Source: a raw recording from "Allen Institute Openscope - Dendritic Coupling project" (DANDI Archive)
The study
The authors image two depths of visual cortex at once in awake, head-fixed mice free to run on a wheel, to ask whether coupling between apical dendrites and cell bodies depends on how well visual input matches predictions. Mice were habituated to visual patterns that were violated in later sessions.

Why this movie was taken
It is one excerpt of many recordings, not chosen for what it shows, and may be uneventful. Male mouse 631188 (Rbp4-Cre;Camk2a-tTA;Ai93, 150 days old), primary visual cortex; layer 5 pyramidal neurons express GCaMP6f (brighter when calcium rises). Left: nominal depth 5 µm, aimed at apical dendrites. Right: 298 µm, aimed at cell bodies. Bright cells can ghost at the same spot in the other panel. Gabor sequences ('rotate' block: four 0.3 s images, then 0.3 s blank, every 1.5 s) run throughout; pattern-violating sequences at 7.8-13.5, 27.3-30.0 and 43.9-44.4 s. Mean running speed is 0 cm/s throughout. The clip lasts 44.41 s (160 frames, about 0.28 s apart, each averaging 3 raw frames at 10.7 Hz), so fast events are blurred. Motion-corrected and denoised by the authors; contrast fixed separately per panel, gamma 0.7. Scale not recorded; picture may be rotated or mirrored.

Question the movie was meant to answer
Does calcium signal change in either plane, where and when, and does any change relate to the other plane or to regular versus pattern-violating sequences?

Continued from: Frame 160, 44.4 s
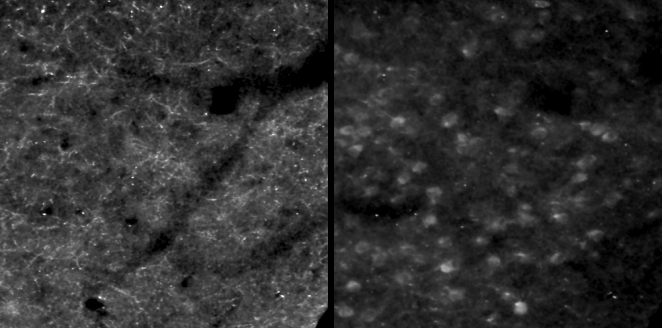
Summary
Layer 5 pyramidal neurons integrate input on deep basal dendrites and superficial apical tufts. Spikes or dendritic calcium spikes admit calcium, which GCaMP6f reports. Here, somata fired sparsely and in turn, mostly with transients lasting about a second or less (for example 0.6, 6.4, 14.5, 24.6 and 43.3 s). Superficial branches flared along their lengths at 3.1-3.9, 7.8-8.4 and 21.5-22.1 s, then rejoined the resting mesh within about a second, while co-active somata cleared more slowly. Such brief, extended flares fit dendritic calcium spikes or back-propagating bursts, probably in single tufts.

The first two flares lit the same branches, and one lower soma was the only cell to rise strongly in both. That soma also fired at 2.0 s with almost no branch signal. The flare at 21.5-22.1 s lit other branches, together with a second lower soma that had fired at least as strongly at 17.0 s without them. After 22 s no broad tuft event appeared, somatic activity thinned, and small segments and puncta supplied most of the superficial change.

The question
The movie answers partly. Calcium clearly changes in both planes: somata throughout, superficial branches in the three flares, and local segments or puncta between. Two soma-branch pairings appear, one of them twice, each with a burst of the same soma that left the branches dark. This is what asymmetric coupling would look like: in other work about 40% of somatic transients fade before the distal tuft, while almost no tuft events lack a somatic one (PMC6974354). No trunk was traced, and two coincidences could be chance, so coupling is possible but unproven.

Neither plane shows a distinct violation response. Deep calcium onsets ran at about 4.1 per second in the first violation, against 3.1 before and 3.5 after it. They ran at 3.2 per second in the second, against about 1.5 either side. These modest excesses rest on one period each, and four of the second period's nine onsets fell in the burst at its nominal start. A recording of the same mouse without violations swung between about 2 and 7 per second over three-second spans and also held broad tuft flares. In a related dataset only the fourth image of a violating sequence was unexpected (PMC10192216). If so here, the activity at 7.8 and 27.4 s came too early, and the third violation had not yet shown its unexpected image.

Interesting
1. Two neighbouring lower somata behaved differently. One stayed high for most of 0.6-18.7 s, but dipped at about 9 and 16 s and refilled each time, so it fired repeatedly; it then faded into its surroundings. The other began at the display limit and sank over about nine seconds with only small rises, which could be tapering firing or slow clearance. Confidence in the pattern is high, in the second cell's cause low. Cell-attached recording during imaging would separate them.

2. At least five well-separated superficial puncta beyond the large vessel brightened together at 15.9, 20.3, 35-37 and 42.2 s with no lit branch between them. They may be boutons of one layer 5 axon in layer 1, making some superficial signal axonal output rather than tuft calcium. The slow rise before 36 s could include a focal shift. Confidence is moderate to low. Synaptophysin-tagged GCaMP, or reconstruction after imaging, would test it.

3. Deep onsets fell from about 3-4 per second before 22 s to about 1.5 afterwards outside the second violation, and all broad tuft events came early. Overall fluorescence also dropped by 12-18%, so bleaching or focus may contribute, besides adaptation, an arousal change or chance. Activity rose instead in another clip from this mouse, in area LM. Confidence is low from one clip. Longer recordings with pupil tracking and shuffled sequence order would distinguish these.

